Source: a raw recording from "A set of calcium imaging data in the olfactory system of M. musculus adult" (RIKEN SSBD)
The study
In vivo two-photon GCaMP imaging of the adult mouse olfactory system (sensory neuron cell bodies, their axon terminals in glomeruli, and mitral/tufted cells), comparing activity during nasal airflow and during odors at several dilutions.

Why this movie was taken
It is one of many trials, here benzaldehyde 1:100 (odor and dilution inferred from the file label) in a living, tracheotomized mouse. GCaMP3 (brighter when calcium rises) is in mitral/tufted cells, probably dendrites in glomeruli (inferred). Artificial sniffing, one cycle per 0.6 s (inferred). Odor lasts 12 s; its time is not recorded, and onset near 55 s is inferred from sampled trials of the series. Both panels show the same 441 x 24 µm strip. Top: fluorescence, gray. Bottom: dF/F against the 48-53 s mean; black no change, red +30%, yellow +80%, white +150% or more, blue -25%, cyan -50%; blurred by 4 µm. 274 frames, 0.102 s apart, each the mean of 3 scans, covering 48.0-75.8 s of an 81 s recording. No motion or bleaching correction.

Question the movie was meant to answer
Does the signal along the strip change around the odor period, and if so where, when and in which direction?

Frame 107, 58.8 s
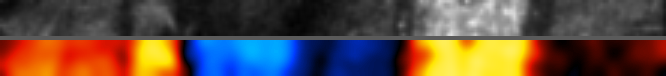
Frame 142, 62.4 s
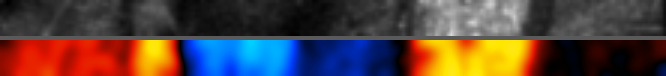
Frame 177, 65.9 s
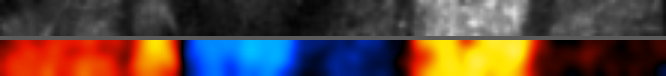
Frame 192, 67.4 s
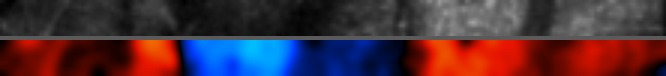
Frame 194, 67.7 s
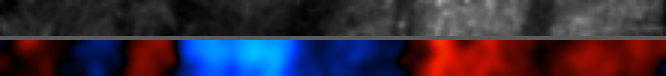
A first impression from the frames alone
An airflow-paced glomerulus stays silenced for more than 8 s after the excitation ends. Seen: tufts that beat about 13% either side of their mean with every 0.6 s sniff before odor fall 33-36% below it, lose the rhythm, and are still 31-33% below at the last frame. Excitation in the other domains collapsed near 67.4 s. The tufts remain far below their own pre-odor troughs of 13-15%, so the suppression removes tonic as well as sniff-locked calcium. Known: lateral and presynaptic inhibition can suppress mitral/tufted output. Inference: suppression this complete and long suggests sustained inhibition, lost sensory input (adaptation or depolarization block of the axons), or slowly clearing odor acting on the receptor. Sniffs that still drive the broad domain argue against missing airflow. Other trials of the series reportedly repeat the suppression, although in one of them a weaker rhythm survives.

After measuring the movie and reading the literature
Odor briefly excites, then silences, an airflow-paced glomerulus
In one field of view in a mouse's smell center, a patch that pulses with each puff of plain air brightened at the first breath of a strong odor, then dimmed far below normal and, in 4 of 4 recordings, was still dim about eight seconds after neighboring patches had quietened, although its pulse was starting to return.

The cause is untested: no sensory-axon recording, blockers, air-only trials, odor trace or second label is available. What follows concerns one domain in one field, seen in 4 of 4 trials of one odor at one dilution.

The domain, probably mitral/tufted dendrites of one glomerulus (inferred), pulses with artificial sniffs of plain air, 13.5% either side of its mean at 1.67 Hz. When benzaldehyde arrives near 55 s it does not simply go dark. It first brightens by 53-83% in 4 of 4 trials, then decays within about a second or two to below its old troughs. In the main movie it settles 35-37% below baseline and is still 33% down in the last second, about 8 s after excitation elsewhere collapsed. The first reader's core observation therefore holds.

Three corrections follow. Loss of rhythm during odor is near-complete in only 2 of 4 trials; 14.8% and 40.7% remain in the other two. After odor, at about 68-72 s, the rhythm is at most 5% of its old size in 4 of 4. And the silence is not open-ended: rhythm begins to return at 71.7-73.7 s in 4 of 4, though the mean has recovered only 11-40% when the excerpt ends.

The rhythm that survives in trials 15 and 11 is probably not leftover airflow pacing. Before odor the domain beats roughly opposite to a neighbor; during odor the two are nearly in step, and later they are roughly opposite again. In trial 15 this rhythm stops after odor while the mean sinks further, which argues against complete depolarization block there. Return to exactly the original phase could not be shown, since it depends on the assumed sniff period.

I favor lost sensory drive after overstimulation (about 45%) over recruited inhibition (about 38%); the margin is small. Lingering odor could prolong it, but the indirect test went against that: a second suppressed domain recovered in trial 11 before a residual beat faded elsewhere, and residual activity did not predict recovery.

Display processing changes the measured size, not the event: the drop appears in both panels, and the same averaging preserves rhythm in neighbors. Position and fine contrast are stable in the main movie, but landmark contrast halves in trials 11 and 12, so a small focus change there remains possible.

The nearest paper I opened, PMC8059884, reports mitral/tufted suppression with reduced glutamate and strong adaptation at high concentration. What is left as new is the sniff-resolved sequence in an airflow-paced domain. The likely source paper could not be read and may plot it. I score it as a reproducible new case of a known kind.

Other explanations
1. Inhibition recruited by odor (within or between glomeruli) and outlasting it: about 38%. For: L and B strongly driven; T15 deepens after odor ends; model and M/T imaging support interglomerular suppression. Against: would have to outlast the neighbors' collapse by about 4-6 s before rhythm starts to return; in print suppressed M/T calcium was nearly always accompanied by reduced glutamate. May coexist with lost drive.
2. Odor inhibiting the receptor: about 9%. For: cited as a cause of reduced drive. Against: first-sniff excitation in 4 of 4.
3. Focus, motion, bleaching or display as main cause: about 4%. Against: at odor onset in 4 of 4, rhythm returning in 4 of 4, T14 contrast and position stable. For: dot contrast halves in T12 and T11, a late 2 px shift in T12, and no second label.
4. Blood-flow absorption: about 2%, not measured.
5. Missing airflow: about 1%; other domains beat at 1.67 Hz throughout.
Remaining about 1%: other.

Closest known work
NEAREST OPENED: PMC8059884 (passages). Same: M/T suppression below baseline, usually accompanied by reduced glutamate input; higher concentration turns sustained input into strongly adapting input. Differs: 4 s odors, and the passages read do not follow an airflow-paced glomerulus through and beyond odor. Left as new here: sniff-resolved order of excitation, dimming, post-odor silence and partial return, in one domain, 4 of 4 trials.
PMC4585128 (opened): 30 s odor reduces M/T-layer odor responses for minutes, attributed to peripheral adaptation; does not test baseline airflow rhythm in the passages read.
PMC11908152 (opened): suppressed and non-monotonic M/T glomeruli, benzaldehyde included; attributed to intra- and interglomerular inhibition.
PMC6597857 (opened): artificial inhalation, rare suppression, small post-odor transients ascribed to incomplete odor clearance.
PMC7378796 (opened): sniff-locked baseline and odor-evoked phase shifts in putative mitral cells.
PMC7335155 (opened): antagonism in sensory neurons, mostly mixtures.
PMC13116878 (opened): airflow-driven basal glomerular activity.
PMC3610170 (opened): M/T imaging, awake and anesthetized; no matching silence in the passages read.
NOT READABLE: Lecoq et al. 2009 (PMC6666444), cited by several of these for peripheral adaptation at high concentration; perhaps the closest mechanism.

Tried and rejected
Residual odor as the timer: not supported (T11 order reversed; no correlation with B, n = 4). Exact phase return: withdrawn, depends on the sniff clock. 'Rhythm at background during odor': withdrawn. Raw data processing: dF/F division, detector offset and black point alter the size of the loss but the drop is in both panels. Averaging 3 scans (0.102 s) cannot alias a 0.6 s cycle into silence, and the same processing shows rhythm in L, B and the strip. The 4 µm blur is small beside a roughly 56 µm region. Excerpting to 48.0-75.8 s hides full recovery, so total duration is unknown. A single-plane strip cannot exclude axial motion. Bleed as the source of T15's rhythm: L's odor rhythm is larger in T14 (0.20) than T15 (0.15), yet A's is 0.006 vs 0.051, across all of A. Lateral shift: mostly below 1 px; the apparent -2 px around A in odor (T14, T15, T12) may be biased by brightened neighbors and is gone at 69-72 s while A stays dark.

